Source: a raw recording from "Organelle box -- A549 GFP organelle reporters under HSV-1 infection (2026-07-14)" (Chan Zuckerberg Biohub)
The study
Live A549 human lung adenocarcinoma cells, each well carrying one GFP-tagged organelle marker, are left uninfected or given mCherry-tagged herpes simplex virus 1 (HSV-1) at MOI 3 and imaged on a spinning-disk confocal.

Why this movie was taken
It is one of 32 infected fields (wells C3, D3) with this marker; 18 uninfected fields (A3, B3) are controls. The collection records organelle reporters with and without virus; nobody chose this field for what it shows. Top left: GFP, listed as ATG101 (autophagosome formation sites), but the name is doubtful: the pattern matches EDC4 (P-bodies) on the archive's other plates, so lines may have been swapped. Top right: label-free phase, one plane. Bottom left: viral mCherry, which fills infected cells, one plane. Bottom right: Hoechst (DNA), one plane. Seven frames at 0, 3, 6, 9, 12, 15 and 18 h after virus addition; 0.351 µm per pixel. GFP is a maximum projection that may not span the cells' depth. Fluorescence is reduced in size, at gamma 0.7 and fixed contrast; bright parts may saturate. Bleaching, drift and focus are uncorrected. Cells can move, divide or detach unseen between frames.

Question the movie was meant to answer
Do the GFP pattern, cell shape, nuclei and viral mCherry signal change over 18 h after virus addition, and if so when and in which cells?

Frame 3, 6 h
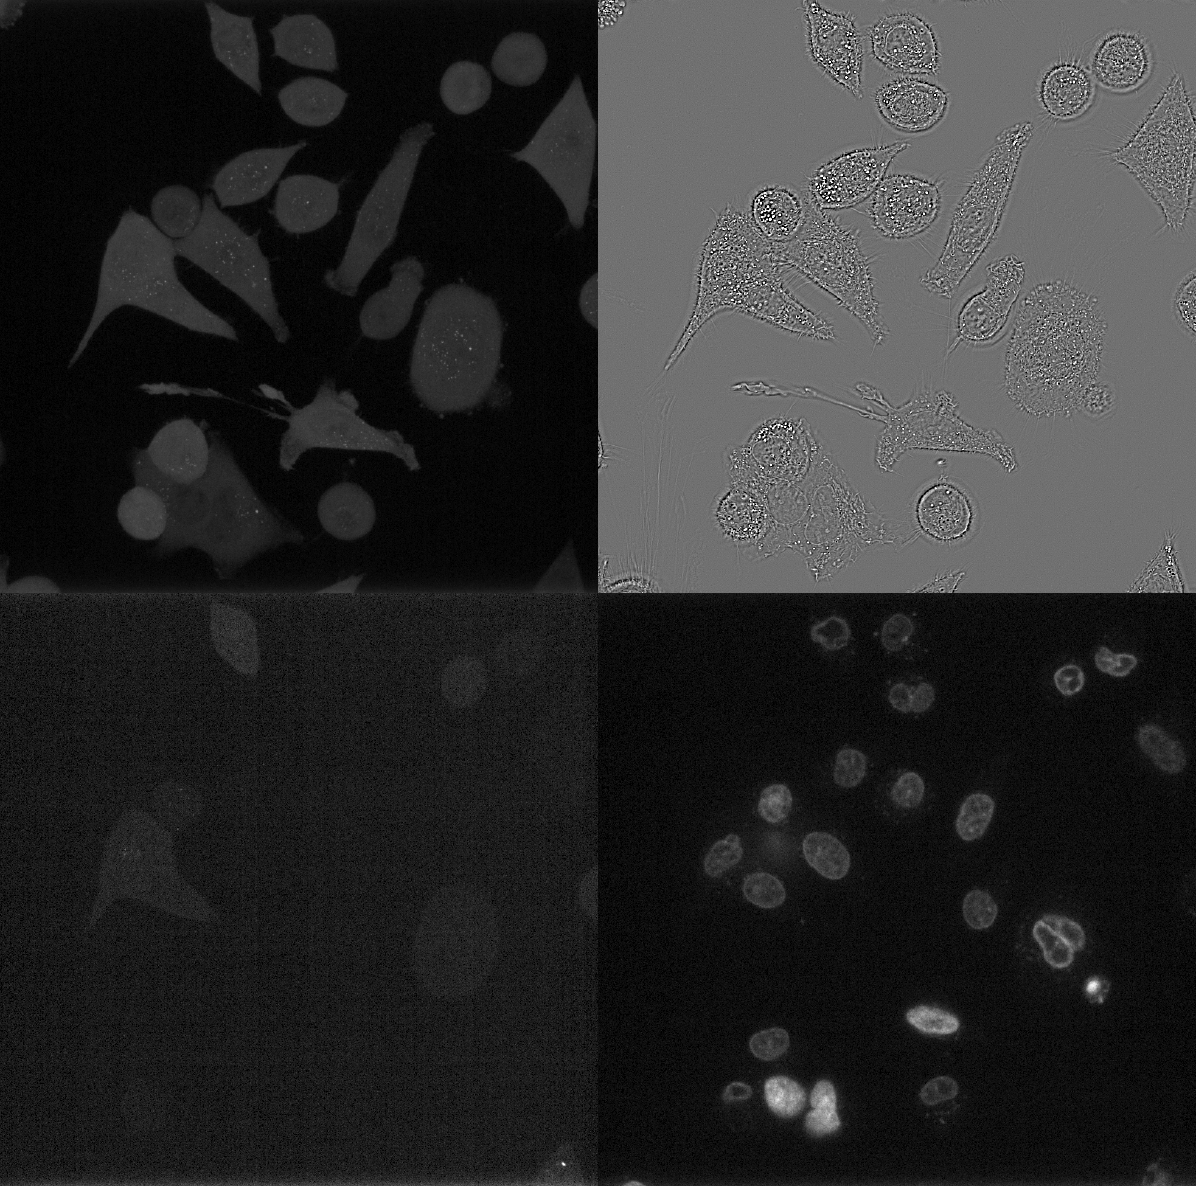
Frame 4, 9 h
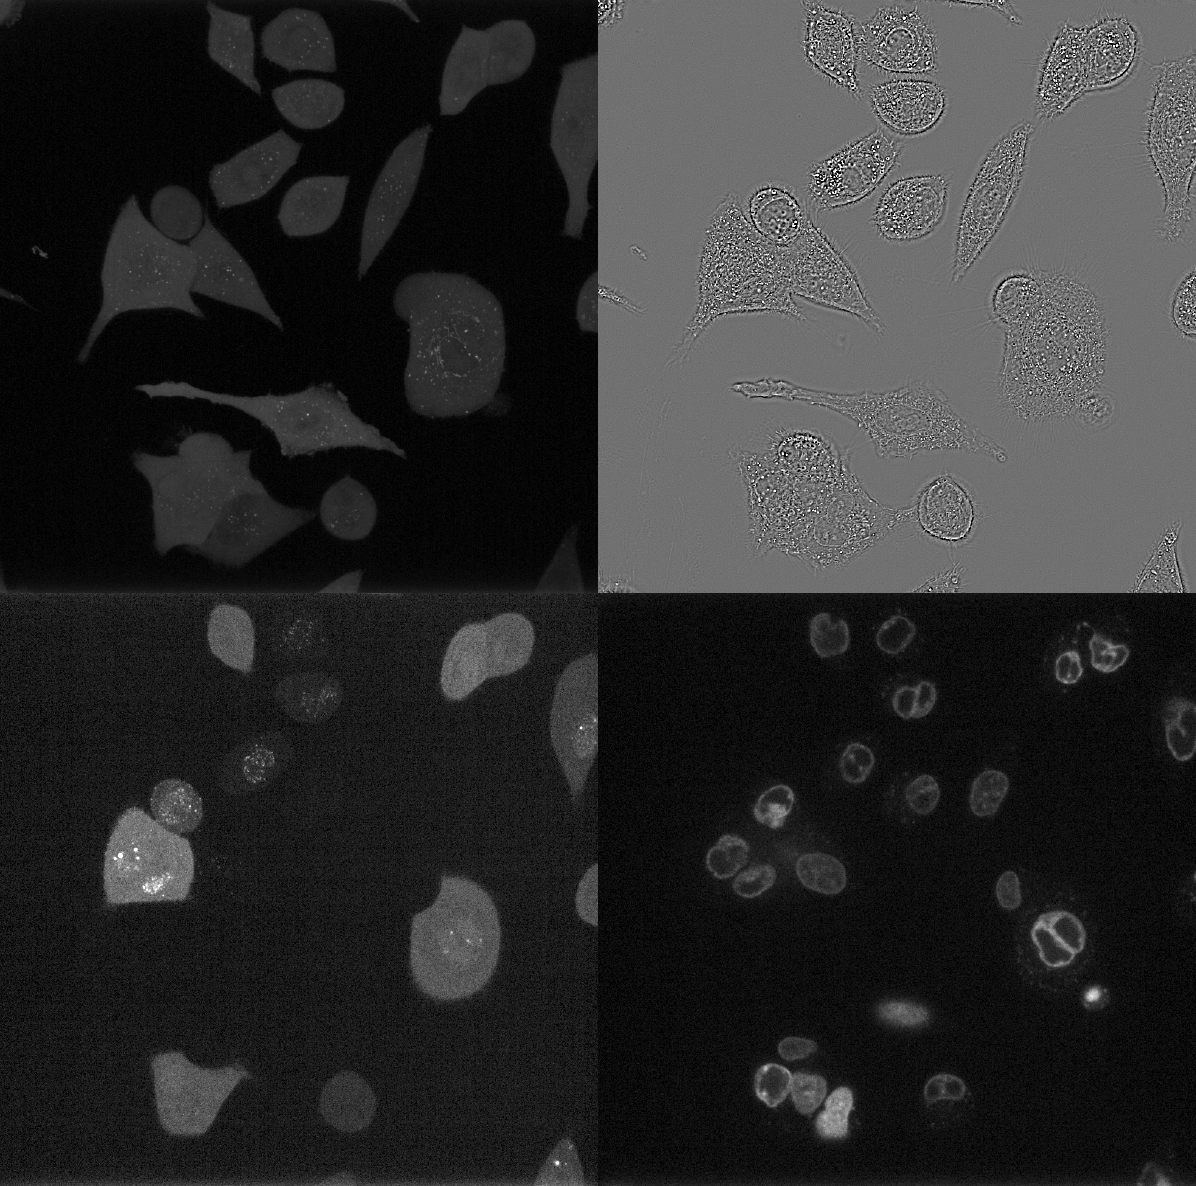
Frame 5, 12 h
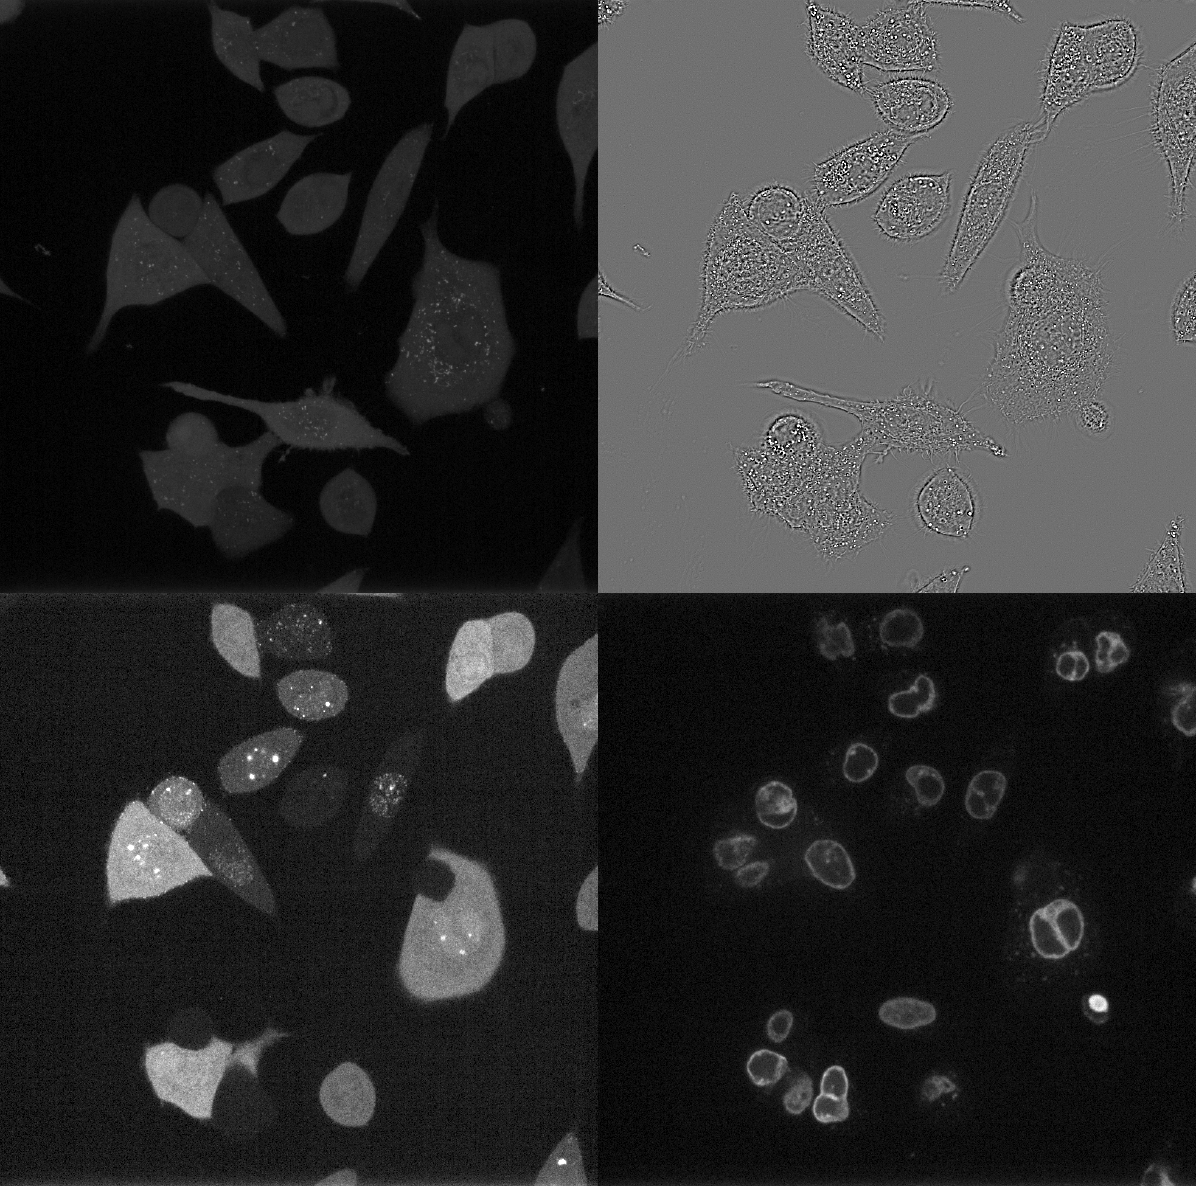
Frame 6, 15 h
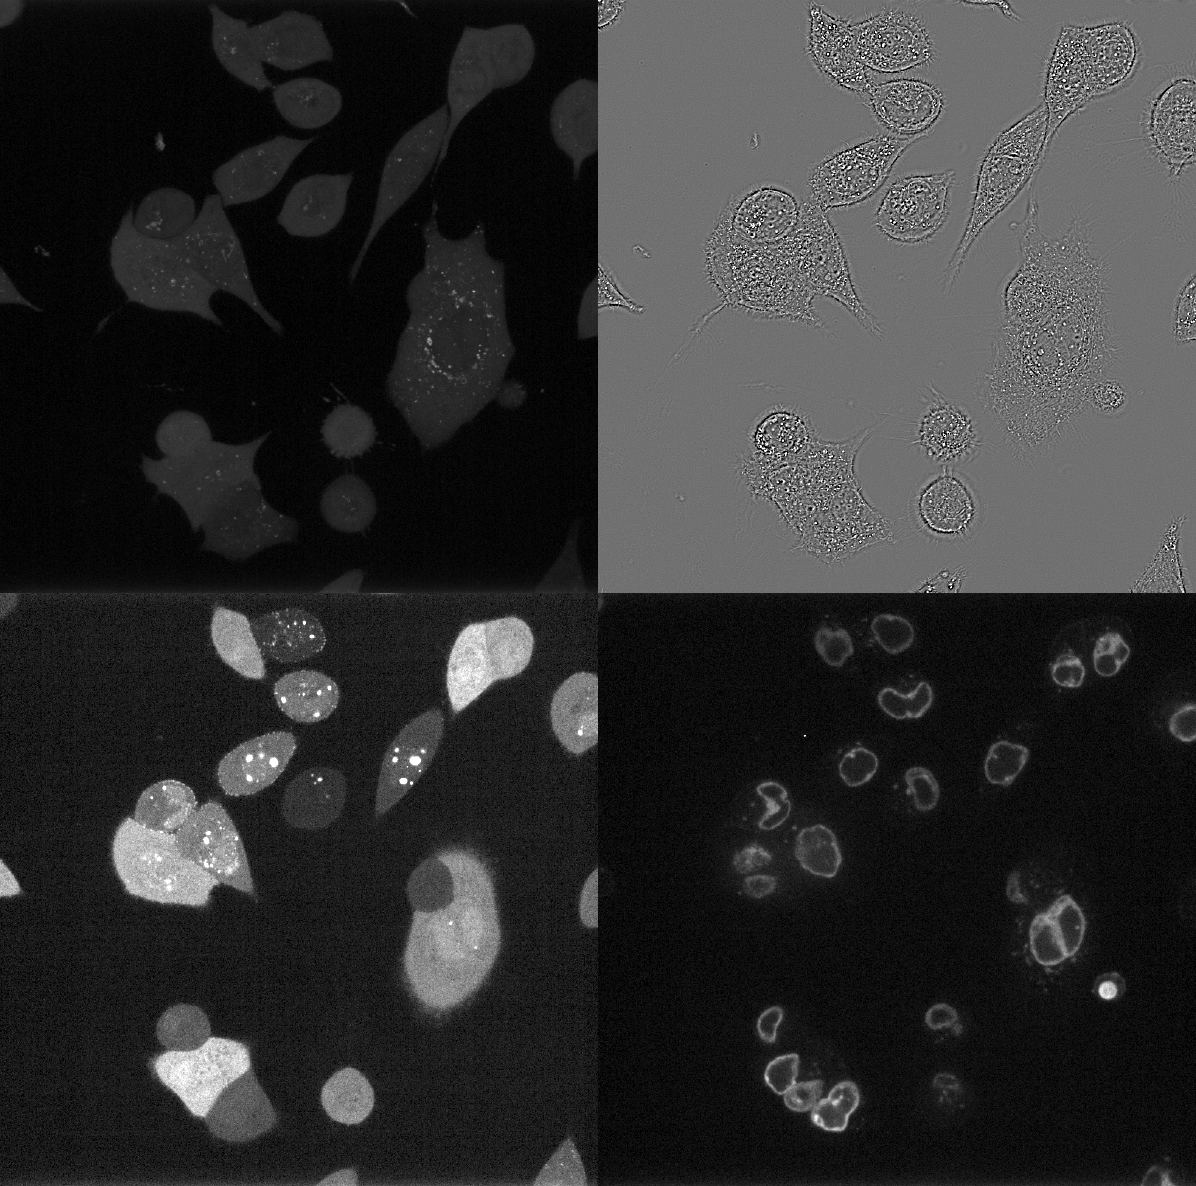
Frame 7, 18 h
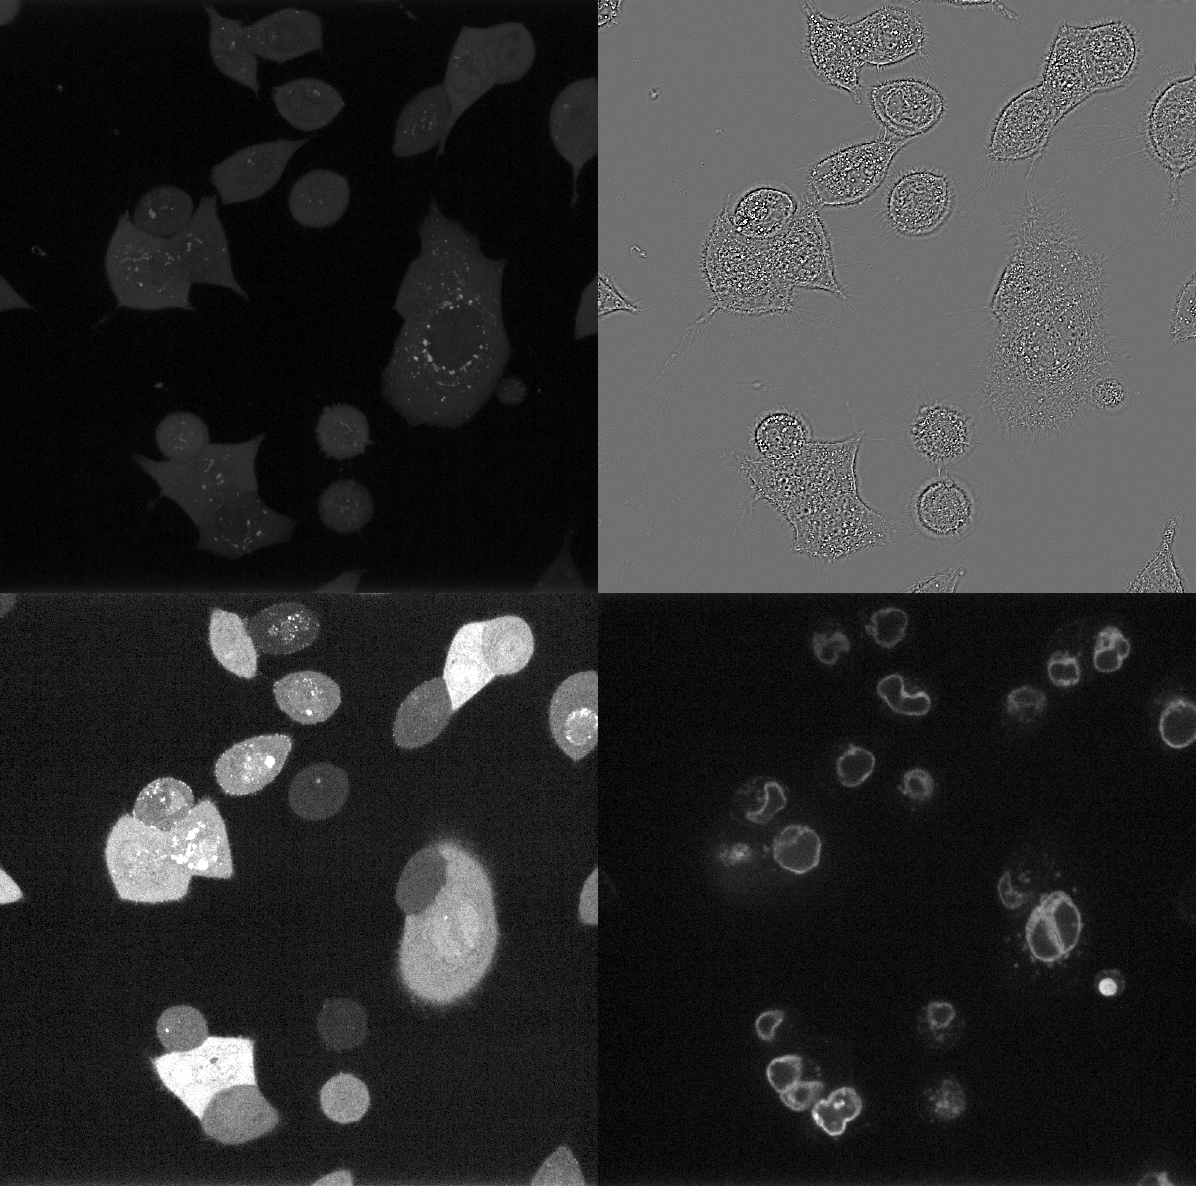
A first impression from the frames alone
Nuclear foci coarsen and then disappear in some cells but persist in others. Seen: fine speckles in the spindle cell at 12 h become a few large bright foci at 15 h, and at 18 h the retracted cell is mostly diffuse. The two-armed cell has large foci at 9 and 12 h but looks mostly evenly filled at 15 and 18 h. The tapered neighbour still has large, crowded foci at 18 h and the upper elongate cell keeps some. Established: HSV-1 replication compartments grow and coalesce. Inference: loss could mean dissolution, release of tagged protein, or a late nuclear transition. In the spindle cell it coincides with a shape change, so focus loss is a serious alternative.

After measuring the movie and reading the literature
Viral spots mostly vanish as nuclei leave focus
In herpes-infected cells, fine bright viral specks in the nucleus become fewer, larger spots, but in the few cells where the spots seemed to vanish the nucleus had usually slipped out of the single imaged plane, so real dissolving is not shown.

Two tests this question needs are missing: a z-stack of mCherry through the rounding step, and the identity of the tagged protein. The record gives single slices and no name. What follows is limited to four infected movies from two wells.

Seen: infected nuclei first show fine mCherry speckles, then a few large foci. In the spindle cell 10 objects at 12 h become 7 at 15 h and the largest nearly doubles. The largest focus grew in 11 of 13 early transitions and shrank in 2. The uninfected movie opened had none. This matches published coalescence of HSV-1 replication compartments (PMC8123221), though grainy-to-aggregated capsid protein VP26 looks alike. The foci fill a median 12% of the nucleus, inside a larger DNA-poor space, so I do not call them replication compartments.

Seen: foci vanish in the spindle cell at 18 h and fade over 9-18 h in the two-armed cell, which still has dim foci at 15 h, contrary to the first reading. In the spindle cell the nucleus turns at the same step from a crisp ring to a fuzzy cap, area 1567 to 878 px. In the two-armed cell one nucleus becomes a fuzzy patch and one leaves the plane. Persisting neighbours keep crisp rings.

Tested: among 49 transitions where pasted-in foci would have been detectable, loss above 75% was scored in 0 of 33 nuclei that stayed in plane and 8 of 16 that did not. My own audit cuts the second number: one was a segmentation error and two still showed foci, leaving 5 of 14 against 0 of 35, or 4 of 13 against 1 of 36 if the ambiguous C3_5 cell is counted in plane (p values about 0.001 and 0.014 by hand). The cut-offs and audit were made after seeing the data, and transitions within a cell are not independent.

Against my reading: 3 of 32 in-plane unsaturated nuclei lost over half their focus signal and 13 of 32 lost some; the upper cell dimmed in plane (103 to 60); many out-of-plane nuclei kept foci; and no lost focus was seen to return.

Could the data format produce it? Yes. One mCherry plane can miss foci, and fixed contrast with clipping hid foci in three C3_5 cells (36-65% saturated pixels). Clipping is excluded for the spindle cell, where pasted foci recover 85%. The GFP projection is used only for identity.

Inferred: loss is mainly optical, about 70%. Dissolution tied to rounding remains possible, about 15-20%; as a novel, general finding I put it at 12%. Cause is untested. No paper accompanies the data and none was found.

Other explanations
Real dissolution or a late nuclear transition tied to rounding: about 15-20%. For: C3_5 (406,65) loses all foci with a nucleus still visible; 3 of 32 in-plane nuclei lose over half; with looser cut-offs (0.75) 3 of 36 in-plane nuclei lose over 65%. Against: 0 of 33 nuclei scored in plane lost over 75%.
Release of tagged protein to the cytoplasm: about 5%. Diffuse signal rises in losing and persisting cells alike (spindle 0.23 to 0.28, tapered 0.47 to 0.72, upper 0.41 to 0.57); one plane allows no mass balance.
Masking by bright diffuse mCherry and display clipping: explains 3 C3_5 cells (36-65% saturated pixels) and contributes elsewhere; excluded for the spindle, where pasted foci recover 85%, and not sufficient for the two-armed left nucleus (88%).
Nucleus truly shrinking or dying, not leaving focus: about 10%, not separable from one Hoechst plane.
Wrong identity at 18 h: below 5% for the spindle.
Identity of the foci: replication compartments are not established. Foci cover a median 12% of the nucleus (max 33%) inside a larger DNA-poor space. VP26-type capsid-protein aggregates fit as well; untested.

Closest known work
Nearest: PMC8123221 (opened): EYFP-ICP4 HSV-1 compartments in live 3D imaging, 6-9 h; number per nucleus falls, area rises, they coalesce. Same: fewer, larger nuclear foci. Differs: Vero, z-stacks every 10 min, known label; no late disappearance in the passages read. Left as new here: only the unproven disappearance.
PMC3432071 (opened): fluorescent VP26 fusions go from single to grainy to aggregated in nuclei, depending on tag, cell type and stage. Same look; fixed time points; label here unknown.
PMC6546242 (opened): review; replication compartments grow, move, coalesce.
PMC7948757 (opened): nuclear eYFP-ICP0 in discrete structures, later in cytoplasm; cells round late. Differs: nuclear signal falls there, rises here.
PMC5378911 and PMC6832731 (abstracts only): chromatin pushed to the nuclear edge, matching the Hoechst rings.

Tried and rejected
A check overlay was 8 px out of register in x; redone in a check. A check seemed to show 4 in-plane losses: 3 saturated C3_5 cells, 1 large D3_1 focus still visible but removed by the background filter; it also missed the spindle cell (moved over 40 px), added by hand in a check. A check returned no output and is not used. Field drift or defocus tested and rejected. A check audit found the 8-of-16 score includes one segmentation error and two cells whose foci are still visible; two other out-of-plane 'keeps' have unreliable excess values, one of them (C3_5 420,268) looking empty by eye in a bright cell. The search for foci returning with the plane found 9 gains, none a clear return of lost foci.

